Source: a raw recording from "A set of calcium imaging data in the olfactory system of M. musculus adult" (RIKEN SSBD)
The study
In vivo two-photon GCaMP imaging of sensory neurons, their axon terminals in glomeruli, and mitral/tufted cells, comparing activity during nasal airflow and during odors at several dilutions.

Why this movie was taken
It is one of a series of odor trials. The mouse is alive and tracheotomized, with artificial sniffing, one cycle per 0.6 s (inferred). GCaMP3 is imaged in the olfactory bulb in mitral/tufted cells (dendrites in glomeruli, inferred). The odor is triethylamine 1:100 (from the file name). Stimulus times are not recorded; onset at about 55 s is inferred from sampled trials of the series, and offset is unknown. Both panels show the same 509 x 509 µm field (1.99 µm per pixel). Left: fluorescence in gray. Right: dF/F against the mean of 48-53 s; black no change, red +30%, yellow +80%, white +150% or more, blue -25%, cyan -50%. 88 frames, 0.429 s apart, 3-frame running mean, cover 39.9-77.3 s of an 81 s recording. There is no motion or bleaching correction, so drift or focus change can appear as dF/F. Single sniffs are not resolved; fast flicker or banding may be aliasing.

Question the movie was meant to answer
Does fluorescence change around the inferred odor time, and if so where, in which direction and for how long?

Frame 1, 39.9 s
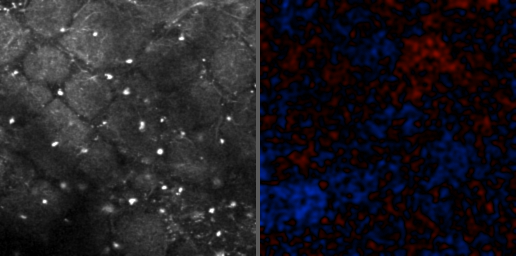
The olfactory bulb's glomeruli appear here as rounded neuropil domains, many roughly 80-100 µm across, separated by thin dark seams that probably hold juxtaglomerular cell bodies and their processes. In mouse, the axons of sensory neurons expressing one receptor type converge on a glomerulus and release glutamate onto the apical dendrites of its mitral and tufted cells, while local interneurons, many of them inhibitory, shape the output. GCaMP3, inferred to be in those dendrites, brightens as calcium enters during activity, so each domain reports one receptor channel after this first synapse. The hair-like strands are probably dendrites; the compact bright spots can't be identified from one frame.

Artificial sniffing draws air through the nose in repeated cycles, and in other work airflow alone activates the sensory axons of about half of all glomeruli (PMC13116878). Triethylamine will test which channels it excites or suppresses above that background.

The bulb is now at rest, about 15 s before the inferred odor onset, but not uniform. One glomerulus-sized patch sits modestly above its later reference level and a few others below it, while most of the field shows only fine-grained noise. The patches' size suggests ongoing or airflow-linked activity in individual glomeruli, though slow focus drift or sniff aliasing could contribute.

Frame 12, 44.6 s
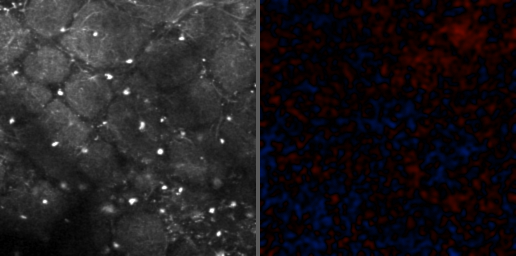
The bulb remains in its resting state, with small, shifting fluctuations and no sustained rise or fall across the glomeruli. The patch that began clearly below reference, in dim neuropil, returns to or slightly above it within about a second, then wavers around it. That speaks against slow focus drift or lasting suppression there. The dim glomerulus that started above reference fades, returns weakly and repeatedly, and now shares its modest rise with neighbouring neuropil.

This recurrence probably reflects mitral/tufted dendrites receiving intermittent spontaneous or airflow-driven input from sensory axons, shaped by local inhibition. Artificial sniffing sampled too slowly could also create the waxing and waning, and in dim neuropil a small absolute change becomes a larger percentage. The glomerular outlines stay in register, so large sideways motion is not the cause. An odor response will have to exceed this wavering background, or hold steady in particular glomeruli.

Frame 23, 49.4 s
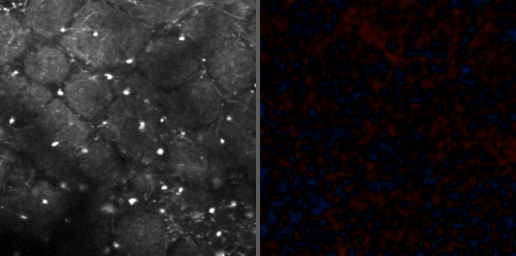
The bulb stays at rest, with no glomerulus holding a rise or fall as the inferred odor onset approaches. The modest rise has passed from the dim glomerulus to the glomerulus beside it, which averages about 6% above reference at 45.1 s, with a core near 10%. It is gone by 46.8 s, reappears faintly near 47.6 s, then fades again. While it is still up, at 45.5 s, the dendritic neuropil of another glomerulus dips briefly to about 4% below reference. Opposite changes in different glomeruli are hard to explain by a uniform brightness or focus shift. They would fit separate receptor channels receiving fluctuating airflow-driven or spontaneous input, perhaps with local inhibition, but sniff aliasing remains possible and the dip is barely above the flicker.

By 49.4 s only a faint, diffuse excess remains. The quieter last second does not show that the network calmed, because these frames now fall inside the 48-53 s reference period and are partly compared with themselves. The earlier wavering is therefore the fairer measure of background for judging triethylamine.

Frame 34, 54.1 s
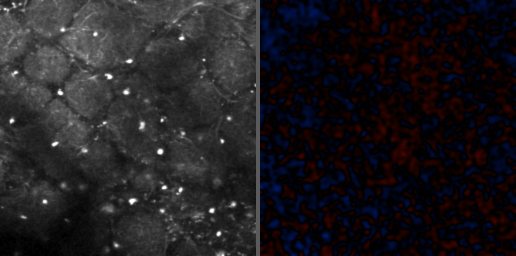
The bulb remains in its wavering resting state, and no glomerulus has begun a sustained response as the inferred odor onset approaches. The clearest change is in the glomerulus beside the dim one, whose neuropil rose near 45 s: it now dips to about 6% below reference at 52.8 s and recovers by 53.7 s. Near 51.9 s the dendritic neuropil of a large glomerulus dips by only 2-3%. A glomerulus at the field's edge swings from faintly above reference to faintly below by 53.2 s and is still low at 54.1 s, while neuropil in and around the dim central glomerulus rises weakly.

These opposing swings in different places fit fluctuating airflow-driven or spontaneous input, with inhibition possibly contributing, though sniff aliasing could produce the same pattern. They are no larger than the earlier wavering. The dips are too brief or too shallow to call suppression, and the somewhat stronger contrast now partly reflects leaving the reference period. Nothing here can yet be attributed to triethylamine.

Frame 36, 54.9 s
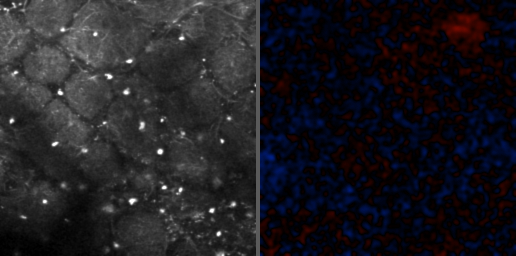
A single glomerulus rises modestly, probably from spontaneous or airflow-driven input. Its neuropil starts to brighten at 54.5 s and by 54.9 s stands out as a patch about 60-75 µm across, averaging about 8% above reference with a core near 10%. Its confinement to one domain argues against a general focus shift. However, the same glomerulus rose about as much near 45 s and dipped near 53 s, so this still lies within its resting wavering.

Sensory axons of one receptor type are probably releasing a little more glutamate onto this glomerulus's mitral/tufted dendrites, which take up calcium through synaptic receptors and voltage-gated channels. The three-frame averaging blurs the start by up to a frame, so the true rise may be sharper.

Weak excess in a neighbouring glomerulus at 54.5 s fades, and the scattered slight dips elsewhere stay within background, so neither recruitment of neighbours nor lateral inhibition is shown. Only a larger or lasting rise would mark the start of a triethylamine response.

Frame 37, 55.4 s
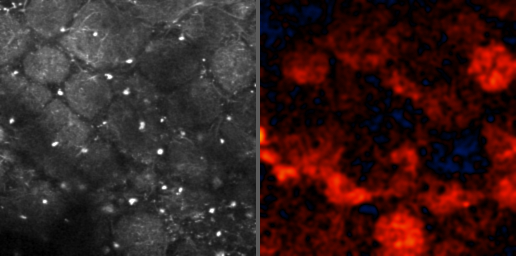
Several glomeruli now become active almost together, probably the true start of the triethylamine response. Within one 0.43 s step, two well-outlined glomeruli brighten across their whole neuropil to roughly 25-30% above reference, crescents of dim neuropil reach about 20-25%, and a third compact glomerulus rises more weakly, to about 12%. In other work, trace amine-associated receptors feed the most amine-sensitive glomeruli of the dorsal bulb (PMC6056506), but the receptors here are unknown. Axons of several receptor types are probably exciting mitral/tufted dendrites and raising their calcium at once.

The apparent selectivity needs caution. The field is scanned line by line over most of a frame, and the early responders cluster among the lines read last, so a difference of a fraction of a second may be scan timing rather than latency. The averaging also understates how steep the rise is.

The glomerulus active at 54.9 s has not climbed further and stays near 8%, so its earlier rise was probably not part of this onset.

The crescent-shaped rises may be dendrites in partly sectioned glomeruli. One dim glomerulus-sized region falls about 3% below reference. Inhibition could do this, but the dip was hinted at before and remains small.

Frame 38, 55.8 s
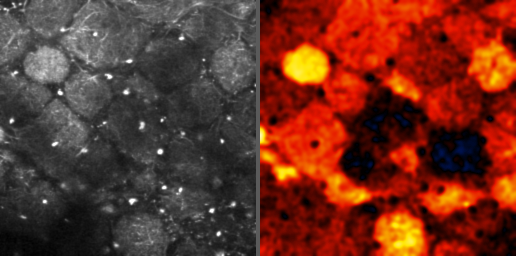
Triethylamine now appears to recruit much of the bulb, and the glomeruli differ in strength. The compact glomerulus that was rising only weakly surges within one step to roughly 80% above reference, making it the strongest of the fully imaged responders. The two others climb more modestly, to about 50-70%, and many of their neighbours reach about 30%.

Different receptor sensitivities probably help set how strongly each channel's axons drive its mitral/tufted dendrites, though out-of-focus light from active neuropil may add to the weaker, broader rise. The compact bright spots stay unchanged within rising neuropil, so they are probably calcium-insensitive or saturated.

A few dim domains do not join. One glomerulus-sized area, already low at 55.4 s, stays about 2-3% below reference, and its borders sharpen mainly because its surroundings brighten. Its failure to rise is clear, but a dip this small is not yet evidence of suppression; local inhibition, reduced airflow drive or a small focus change could each produce it.

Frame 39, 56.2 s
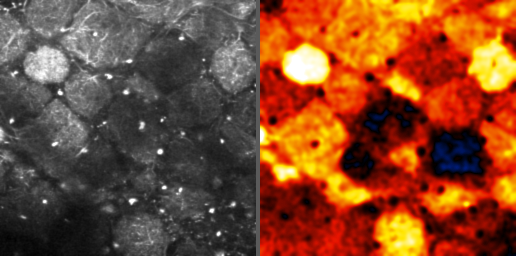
Triethylamine's excitation is still building, and the glomeruli are separating further by strength. The leading glomerulus nearly doubles its response in one step, from about 80% to roughly 145% above reference, near the top of the scale. Several large neighbours climb from about 30% to 50-60%. Of the two earlier-brightening responders, one also doubles, from about 55% to 105%, while the other slows, from about 70% to 90%. Calcium is probably accumulating in mitral/tufted dendrites as sensory axons keep releasing glutamate, with GCaMP3's slow kinetics and the frame averaging smoothing the climb.

A glomerulus directly beside the leader stays near 20-25%, with a sharp border between them. Scattered light therefore cannot explain the main pattern, though it may feed the weakest rises.

The low glomerulus-sized area deepens slightly to about 5% below reference, and the central domain stays near or slightly above baseline. Growing lateral inhibition would fit the dip, but reduced airflow-driven input would too.

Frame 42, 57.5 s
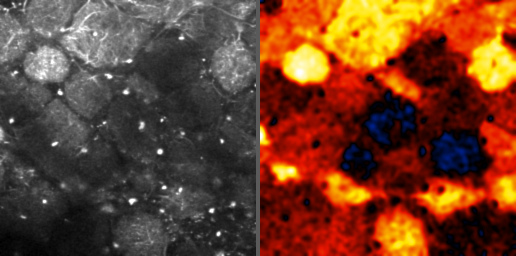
The triethylamine response now splits into brief and longer-lasting channels. The leading glomerulus peaks around 56.7 s at or above the top of the scale, then drops to roughly 120% by 57.5 s. A large, moderately active glomerulus nearby loses about two thirds of its rise, ending near 20%, and several weak responders sink towards baseline. The two earlier-brightening responders also ease, to about 95% and 70%. Meanwhile the large glomerulus with prominent dendrite-like strands keeps climbing, from about 55% to 75%.

Because some channels rise as others fall, neither odor withdrawal nor a focus shift easily explains the whole pattern. Sensory adaptation, presynaptic inhibition of the axons, or inhibition of mitral/tufted dendrites could each end the brief responses, with GCaMP3 slowing the visible decay.

Two patches in and beside the central domain sink to just below reference, by a few percent, while the older low glomerulus deepens slightly to about 6%. Growing inhibition would fit, but fading scattered light from neighbours could also be unmasking existing dips.

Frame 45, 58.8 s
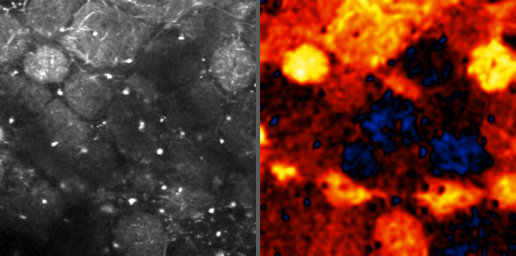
The triethylamine response is now declining in most channels, including the large strand-bearing glomerulus that was still climbing. It tops out near 57.5 s and falls to about 55% by 58.8 s. The leading glomerulus eases from about 120% to just under 100%, more slowly than just after its peak. The strong responder opposite it slips only from about 95% to 85%. GCaMP3's fluorescence can decay within a fraction of a second once calcium falls (PMC4630588), so these dendrites are probably still taking up calcium.

The broader decline fits adaptation of sensory axons or growing inhibition. My earlier argument against odor withdrawal is now weaker: as odor clears, the most sensitive receptor channel could outlast the others.

The smaller central dip fills out into a domain about 70 µm across, only about 3% below reference on average, and the dim upper glomerulus sinks from about 7% above reference to near zero. The glomerular shapes favor loss of airflow-driven activity or local inhibition, but the dips widen as neighbours dim, so fading scattered light probably helps expose them.

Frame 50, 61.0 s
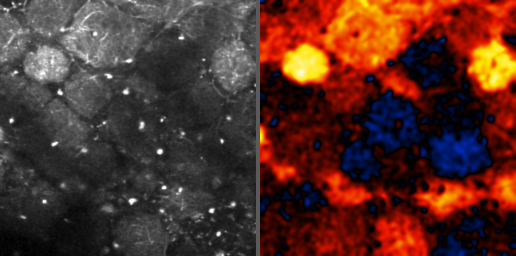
The triethylamine response settles into a slower phase, with two glomeruli sustained while most others fade. The leading glomerulus stops falling and fluctuates between about 90% and 100%, and the strong responder on the opposite side stays around 70-85%. GCaMP3 should lose much of its signal over two seconds without new calcium entry, so sensory axons are probably still driving these dendrites. The strand-bearing glomerulus slips to about 50%, and the dim crescent-shaped responders lose between a sixth and a third of their rise. This gradual, uneven decline fits adaptation or inhibition, though odor clearing at different rates from different receptors remains possible.

The dips become fuller, glomerulus-shaped domains. The oldest is now about 10% below reference after more than five seconds, outlasting the pre-odor wavering, while the central ones reach about 5%. The small central dip barely deepens although the crescent beside it dims, so fading scattered light is probably only a minor contributor there. Local inhibition or reduced airflow-driven input remains likelier, but these frames cannot separate them.

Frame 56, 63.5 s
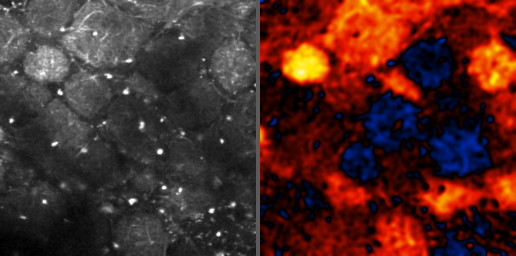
The triethylamine response now narrows towards one strongly driven channel. The compact glomerulus beside the strand-bearing one stays near 85-90% above reference, easing only slightly, while its strong counterpart across the field slips from about 80% to 50-60%. My grouping of these two as equally sustained therefore no longer holds. The second fall is slower than GCaMP3 should decay after calcium entry stops, so its sensory axons are probably delivering less input rather than none, through adaptation or presynaptic inhibition. In other work, the weaker glomerular responses left by a 30 s odor were traced mainly to sensory neurons adapting in the nose (PMC4585128). The strand-bearing glomerulus weakens too, to about 40%. No abrupt shared drop marks odor withdrawal, though slow clearing from a less sensitive receptor channel could look similar.

Meanwhile the dim upper glomerulus fills in as a complete domain about 5% below reference, and the older dips persist with little deepening. Its glomerular boundary again favors local inhibition or lost airflow-driven input, which this movie cannot separate.

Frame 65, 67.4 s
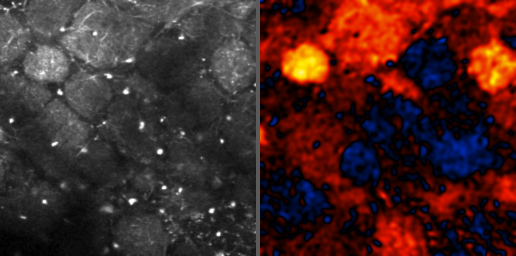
For about three seconds the triethylamine response changes little, then a shared fall begins. Between 66.6 and 67.4 s, the responder in dim neuropil falls from about 40% to 20% above reference, and the strip beside the leader's side of the central domain weakens too. Its sensory axons have probably lost much of their drive, since the fall is quick enough to approach GCaMP3's own decay. Over the same step, the central domain breaks up and returns from about 5% below reference to near it, as if inhibition there were lifting or airflow-driven input returning.

Simultaneous loss of excitation and suppression would fit odor beginning to clear. The strongest glomerulus stays near 75% and its counterpart near 50%, but this does not show that less sensitive channels drop out first. The glomeruli that fall are mostly in lines scanned later in the frame, so the others may simply have been read just before the change.

The two other persistent dips remain. A thin dendrite leading to a bright spot beside the strand-bearing glomerulus has also become easier to see than before odor, so calcium in that process or a small change of depth may contribute locally.

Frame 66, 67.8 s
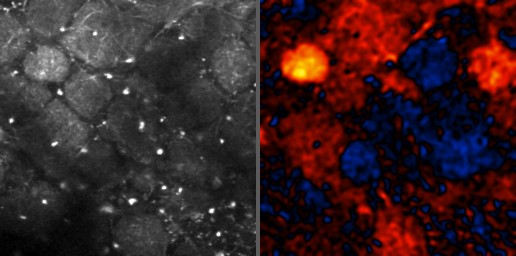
The excitatory response to triethylamine now drops in its strongest channels together, probably because the odor has begun to leave the nose. Within one step, the leading glomerulus falls from about 75% to 60% above reference, its strong counterpart from about 50% to 33%, and the strand-bearing glomerulus from about 35% to 20%. Their sensory axons have probably lost much of their drive at once, and the frame averaging may hide a steeper fall. Coming within a frame of the drop in dim neuropil, this looks like one general offset read at slightly different scan times, although shared inhibition could look similar.

Weak responders near the leader hold at roughly 10-15%, so a uniform brightness or focus change is unlikely.

The suppressed glomeruli do not recover with this fall: the compact one and the dim upper one each deepen slightly, to about 8% below reference. Inhibition or reduced airflow-driven input may outlast excitation there, though it is too early to tell.

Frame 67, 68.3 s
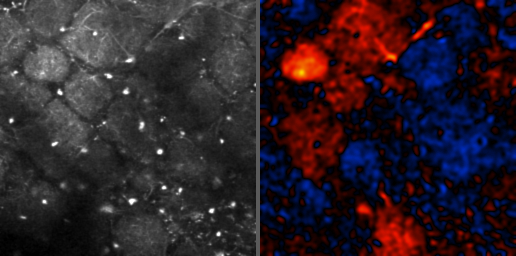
Excitation is now collapsing fastest in the strong counterpart glomerulus, which falls from about 33% to 6% above reference in one step, leaving only a patchy rise. That is about as quick as GCaMP3 can report, so its sensory axons have probably nearly stopped driving its mitral/tufted dendrites. The leader, scanned in the same lines, keeps more of its response, falling from about 60% to 40%. A well-outlined glomerulus at the field's edge holds near 22%, and the weak responders beside the leader barely change. These differences are not explained by scan timing and fit triethylamine clearing with the more sensitive channels still driven, though stronger inhibition of some channels could look alike.

The strand-bearing glomerulus fades further, but a thin dendrite-like process beside it stays elevated. It may be clearing calcium slowly, but a paired rise and dip at a neighbouring bright spot suggests slight tissue movement, well under a micrometre sideways.

The suppressed glomeruli persist at about 10% below reference. Shallow dips now spread diffusely around the dim upper one, blurring its border; lost scattered light or a small focus change is as likely there as new inhibition.

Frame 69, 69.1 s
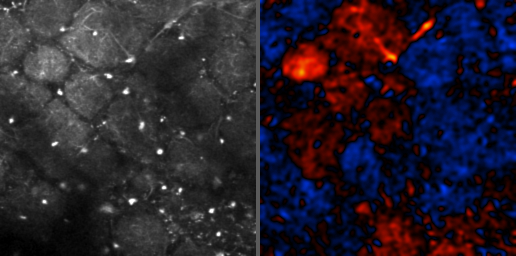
Triethylamine's excitation keeps draining from the bulb, while the central domain rises above reference. The leader eases from about 40% to 30% above reference, the edge glomerulus from about 22% to 12%, and the strand-bearing one dims as well. The strong counterpart loses its patchy rise and ends slightly below reference, so its sensory axons have probably stopped driving its dendrites. This broad decline strengthens the case for odor clearing.

The central glomerulus, the domain whose dip broke up by 67.4 s, climbs to about 6% in two steps, with a glomerular outline. Rebound after inhibition, or returning airflow-driven input, could produce this, but the rise is within the earlier wavering and must persist to count.

The compact suppressed glomerulus stays about 8-9% below reference. Meanwhile the older low glomerulus begins to blend into shallow dips that widen around the dim upper one and beside former responders; post-response inhibition is possible, but such diffuse spread also fits lost scattered light or a small focus change.

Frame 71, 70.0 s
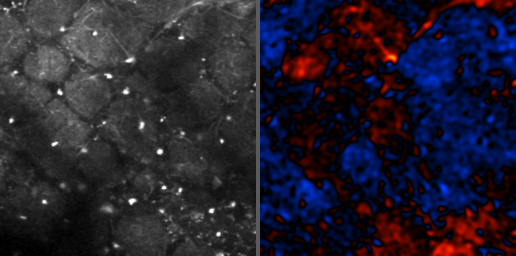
Triethylamine's excitation is now nearly spent in several former responders. The leader falls from about 30% to 14% above reference and becomes patchy, while the weaker glomeruli beside it return almost to reference. Their sensory axons are probably delivering little odor-driven input, leaving mitral/tufted dendrites to clear the remaining calcium.

The central glomerulus holds its modest rise of about 5%, making a brief fluctuation less likely; rebound after inhibition or restored airflow-driven input remains possible. The compact suppressed glomerulus stays about 8% below reference, so its reduced activity outlasts most of the excitation.

Neuropil at the field's edge, beside the well-outlined edge glomerulus, instead climbs to about 15%, with a core near 20%, as its neighbours fade. This could be late or post-odor activation. Sideways drift is not the cause, since the tissue has hardly moved that way since odor onset settled. However, a long bundle of fibres also becomes visible farther along its length at 70.0 s. Calcium could rise in those fibres, but tissue probably shifted in depth, making the edge rise and the diffuse dips less certain as neural activity.

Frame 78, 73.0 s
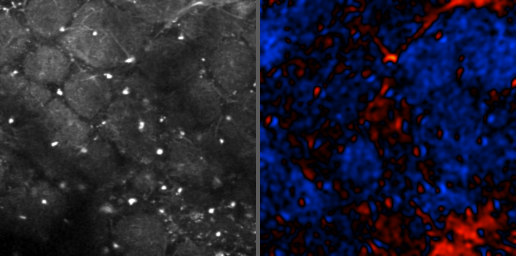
Triethylamine's excitation now ends in the last strongly driven channel, about 17 s after the response began. The leader fades from about 14% above reference to near baseline by 72.1 s and stays there, and the strand-bearing glomerulus settles at reference. Since the shared drop at 67.8 s, the leader has taken over four seconds to empty, longer than GCaMP3 alone should need. Its sensory axons were therefore probably still weakly driven by lingering odor.

The central glomerulus holds its modest rise, about 5-8% above reference, through 73.0 s, although its outline becomes patchier. It has outlasted the earlier wavering, so rebound or returning airflow-driven input remains plausible.

The compact suppressed glomerulus stays about 8% below reference, but its border blurs as shallow dips spread around it and across the neuropil opposite the leader, where the strong counterpart reaches about 12% below. Paired rises and dips at bright spots, and the still-brighter fibre bundle, show the tissue displaced by about a micrometre sideways and perhaps in depth. Widespread post-odor inhibition is therefore unproven, and the persistent edge rise, near 20%, may be partly displacement in depth.

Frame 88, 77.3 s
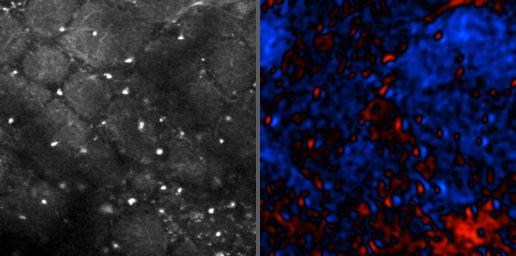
The bulb has lost its strong triethylamine excitation, and no former leading responder switches back on over these four seconds. The compact suppressed glomerulus does not clearly recover: it stays about 7-9% below reference to the end, and its outline fades mainly because the neuropil around it has sunk towards the same level. Its reduced activity may outlast the excitation by many seconds, but now that its border is going, local inhibition or late-returning airflow-driven input cannot be told from the general dimming.

The central glomerulus keeps a patchy rise of about 5% throughout, so rebound or restored airflow drive remains possible.

The dips around the dim upper glomerulus do not recover, and the neuropil beside it deepens to about 20% below reference in the last frame. Paired rises and dips at bright spots strengthen as the tissue drifts slowly sideways, by about 1.5 µm in all, while the fibre bundle's rise shortens, so depth may still be shifting too. Neither these broad dips nor the persistent edge rise, still about 15%, can be securely called neural after-responses.

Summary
In each glomerulus, the axons of one sensory neuron type excite mitral/tufted dendrites, whose calcium GCaMP3 reports, while local interneurons shape the output. Before odor, these channels wavered by under about 10%, probably from spontaneous or airflow-driven input, though sniff aliasing could contribute. Near 55.4 s, several glomeruli brightened almost together, and by 55.8 s excitation had spread widely. The leader peaked around 56.7 s at roughly 150% or more above reference. Weaker channels then sank within seconds, while two strong glomeruli stayed near 50-100% until about 67.4 s, so their axons were probably still driven. A few glomeruli instead fell by about 5-10%, consistent with local inhibition or lost airflow-driven input. Excitation dropped across the field within about a frame around 67.4-67.8 s, probably as triethylamine cleared, and the leader reached baseline near 72.1 s. The compact suppressed glomerulus was still about 8% below reference at 77.3 s, but its surroundings had dimmed too. Slow drift of about 1.5 µm, and probably some depth change, leave the late broad dips and edge rise insecure as neural responses.

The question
The movie answers partly. Fluorescence clearly changes near the inferred onset: glomeruli across the field rise from 55.4 s, and at 58.8 s the strongest still exceed 80%, far above the wavering at 39.9 s. Duration depends on the glomerulus, from a few seconds to about 17 s; at 68.3 s the leader is still raised while its strong counterpart is nearly spent. Decreases are smaller but form glomerulus-shaped domains, about 3-7% deep at 58.8 s and up to about 10% later. Two repeat trials of the same odor show dips in largely the same glomeruli, so suppression is likely, but its cause is unresolved. The edge rise and broad dips after odor also recur in the repeats, so they are odor-locked, but movement or depth change locked to the odor could do this too. Without stimulus times or a blank trial, latency, offset and odor specificity are not established.

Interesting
1. Strength and duration did not go together. The large glomerulus beside the leader lost two thirds of its rise by 57.5 s, while the strand-bearing one was still climbing and others lasted past 67 s. Receptor affinity, adaptation and inhibition may shape each channel separately. I am fairly confident of this pattern, not its cause. Apparent differences in latency are mostly no longer than one line-by-line scan of the field, so they are not secure. Faster imaging at several dilutions, of axons and dendrites separately, would test it.

2. The central domain dipped about 5% during odor, returned towards reference by 67.4 s and stayed about 5% above it from 69.1 s. Similar rises follow the dip in both repeats. Rebound after inhibition or restored airflow drive could explain this. Confidence is moderate, because the rise is small and tissue moved. Motion-corrected repeats, with airflow paused or GABA receptors blocked, would help.

3. The leader took over four seconds to empty after 67.8 s, while its counterpart, scanned in the same lines, lost most of its signal in about one. A more sensitive receptor may detect lingering odor. A similar lag appears in one repeat but not in the other, where both fell together, so my confidence is low to moderate. Measuring odor clearance and comparing thresholds would test this.

